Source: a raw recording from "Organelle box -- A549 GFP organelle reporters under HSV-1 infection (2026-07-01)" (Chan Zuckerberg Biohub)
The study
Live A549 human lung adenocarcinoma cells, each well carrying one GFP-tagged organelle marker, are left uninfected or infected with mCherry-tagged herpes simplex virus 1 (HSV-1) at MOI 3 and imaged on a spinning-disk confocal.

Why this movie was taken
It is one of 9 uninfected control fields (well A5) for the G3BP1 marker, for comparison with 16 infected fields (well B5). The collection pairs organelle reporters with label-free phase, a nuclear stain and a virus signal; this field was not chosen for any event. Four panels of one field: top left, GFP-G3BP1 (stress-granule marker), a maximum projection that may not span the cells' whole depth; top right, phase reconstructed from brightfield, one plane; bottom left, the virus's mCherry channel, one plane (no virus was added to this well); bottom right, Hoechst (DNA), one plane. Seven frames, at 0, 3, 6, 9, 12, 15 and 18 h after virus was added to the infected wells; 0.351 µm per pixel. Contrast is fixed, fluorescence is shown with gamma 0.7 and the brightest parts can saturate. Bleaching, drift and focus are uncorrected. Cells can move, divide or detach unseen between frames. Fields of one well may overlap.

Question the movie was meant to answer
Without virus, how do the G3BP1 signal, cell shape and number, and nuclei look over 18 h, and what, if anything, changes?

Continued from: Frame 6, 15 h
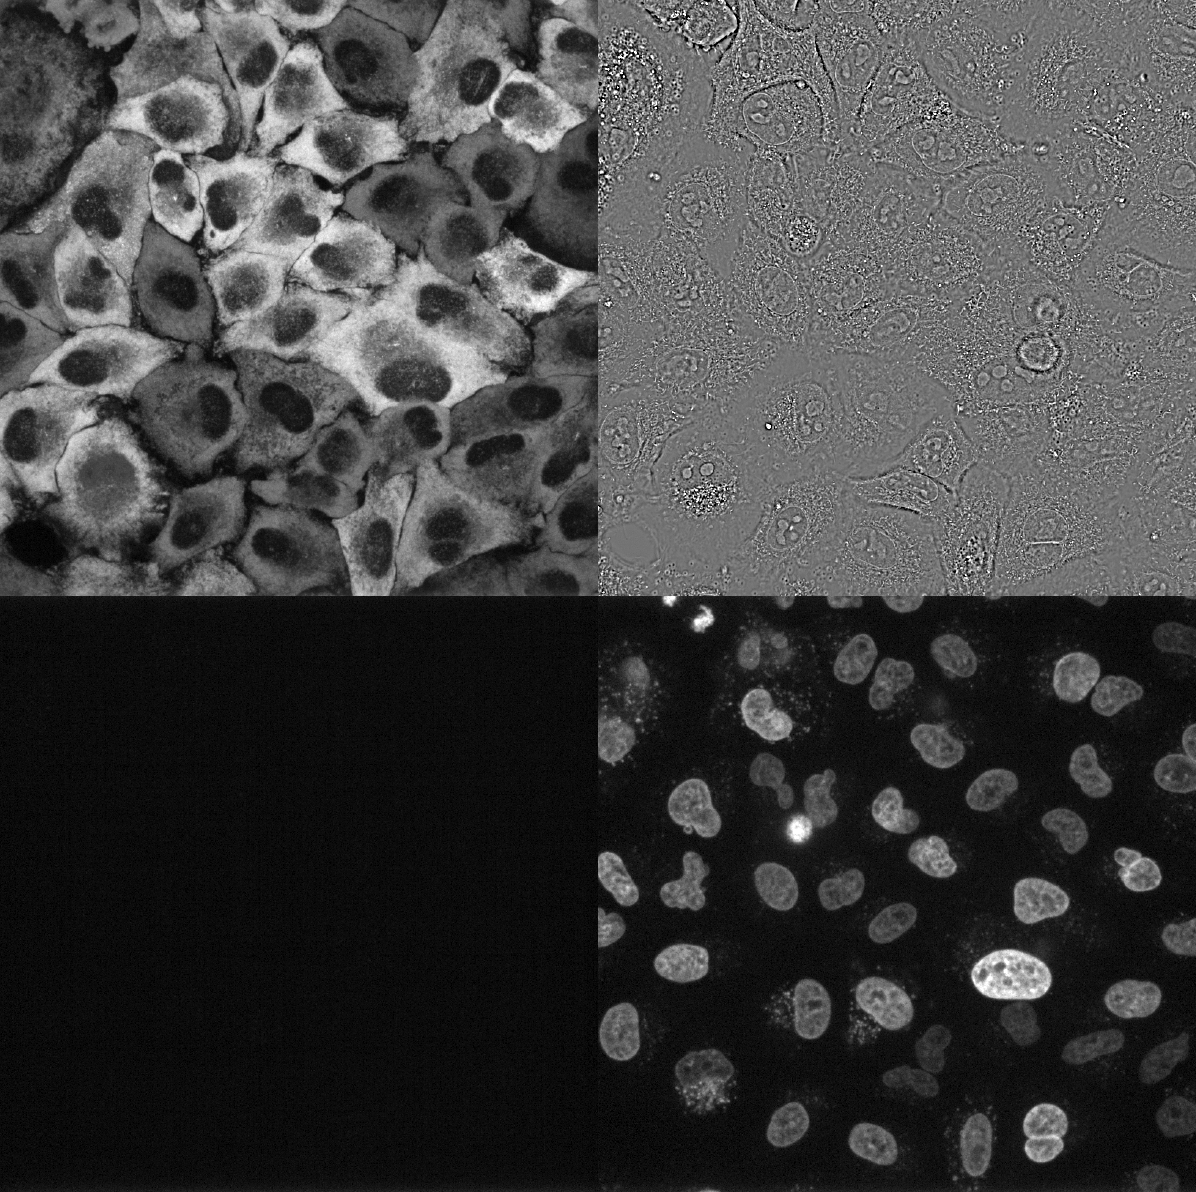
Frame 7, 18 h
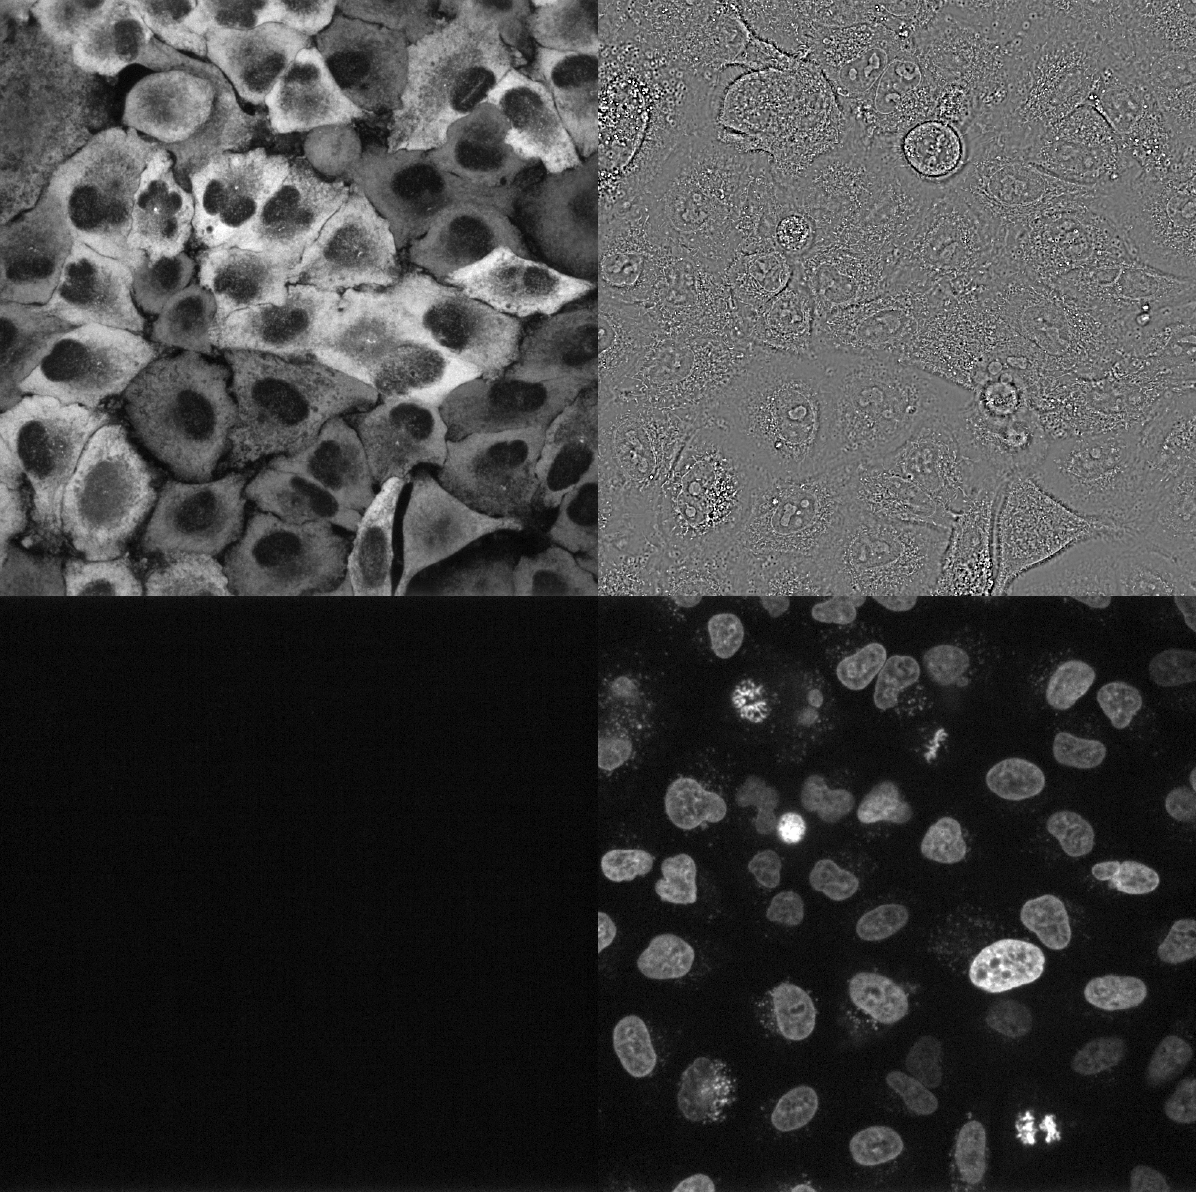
At 18 h the uninfected cells are still dividing despite crowding, with three in mitosis. The upper-left cell, bilobed at 15 h, has drawn in its margin and gathered its chromosomes into a rosette, consistent with prometaphase. To its right, a rounded cell holds a narrow plate, probably metaphase seen edge-on; no flat predecessor is obvious there at 15 h, so it may have moved in. The lower-right cell, apparently binucleate at 15 h, now carries two condensed chromatin masses while staying angular and anchored. This could be early anaphase or two chromosome groups from separate nuclei. Its edge has pulled away from its narrow neighbour, opening a slit. All three have lost the sharp nuclear G3BP1 void, without granules. A shallow darker core remains in the rosette and two-mass cells, probably where the spindle and packed chromosomes exclude the protein.

In the interior, a weakly expressing cell has given way to two small neighbours with small nuclei, probably its daughters. The Hoechst-bright dying body persists nearby.

The focus between the nuclear lobes of one bright cell persists. Similar single or paired juxtanuclear dots are present in about a dozen cells, which suggests a regular, probably centrosome-associated structure rather than a stress response. Over 18 h without virus, cells proliferate with little visible death, and G3BP1 redistributes mainly with mitosis.

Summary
In these uninfected A549 cells, G3BP1 behaves as a dispersed, mainly cytosolic RNA-binding protein, while the cells migrate, divide and fill the open space. No cell becomes filled with stress-granule-like condensates in any frame. At 0 h the cells form islands with gaps, and at least a dozen hold a single or double juxtanuclear G3BP1 focus. By 3–6 h they have respread, and at 6 h one is in mitosis, rounded on retraction fibres with G3BP1 filling the former nuclear space. By 9 h two small pairs, most simply daughters, show G3BP1 again excluded from nuclei, and a third, blebbing pair is replaced by two interphase cells at 12 h, so it was probably finishing division. Anaphase, early prometaphase and possible prophase follow at 12 h, then several new pairs in a nearly continuous sheet at 15 h. Three cells are in mitosis at 18 h. The clearest G3BP1 change is therefore tied to the cell cycle: the sharp nuclear void fills when the envelope opens and returns after division. Compact Hoechst-bright bodies suggest occasional death; the one beside the foci-bearing cell may be a single body that leaves and re-enters focus.

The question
Without virus, G3BP1 stays diffuse and mostly cytoplasmic, with small juxtanuclear foci but no widespread granules. Cells spread, migrate and pack together, covering about 60% of the field at 0 h and 97% at 18 h, and nuclei rise from about 33 to about 55, through division and some immigration. Most nuclei remain oval or lobed, apart from mitotic chromatin at 6, 12, 15 and 18 h. The brightest-Hoechst nucleus never divides; it widens from roughly 290 to 360–390 µm² while its Hoechst dims. The mCherry channel stays dark. This movie answers the question clearly for this field, best in the 0, 6, 9, 15 and 18 h frames. It is only a partial answer for the condition: three-hour gaps could hide brief granules, detached dead cells would be missed, and this is one of nine fields.

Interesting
1. The lower-right cell keeps two touching nuclei from 0 to 15 h, then appears in mitosis at 18 h with two chromatin masses. A binucleate cell may be re-entering division, but early anaphase and separate chromosome groups remain indistinguishable. Identity across gaps is fairly secure. Imaging every few minutes with tubulin and centrosome markers would show the spindle and the daughters' fates.

2. A lower-left cell carries Hoechst-positive puncta beside its nucleus, matching granular material in phase. Its nuclear G3BP1 void grows gradually shallower, from about 0.17 of the surrounding cytoplasm at 0 h to 0.35 at 18 h, without condensed chromosomes. The puncta could be lysosomes or autofluorescence, and the filling could be overlying cytoplasm in the projection. I am confident of the pattern, not the cause. LysoTracker, an unstained control and G3BP1 z-stacks would separate these.

3. Small G3BP1 foci sit singly or in pairs beside the nucleus or in its notch, within a paler zone of cytoplasm, in at least a dozen cells at both 0 and 18 h. Their number and place suggest a centrosome-associated structure, but signal bleed or a small aggregate is possible; confidence is moderate for the pattern and low for the identity. Pericentrin and poly(A) RNA staining, photobleaching recovery and cycloheximide would test this.

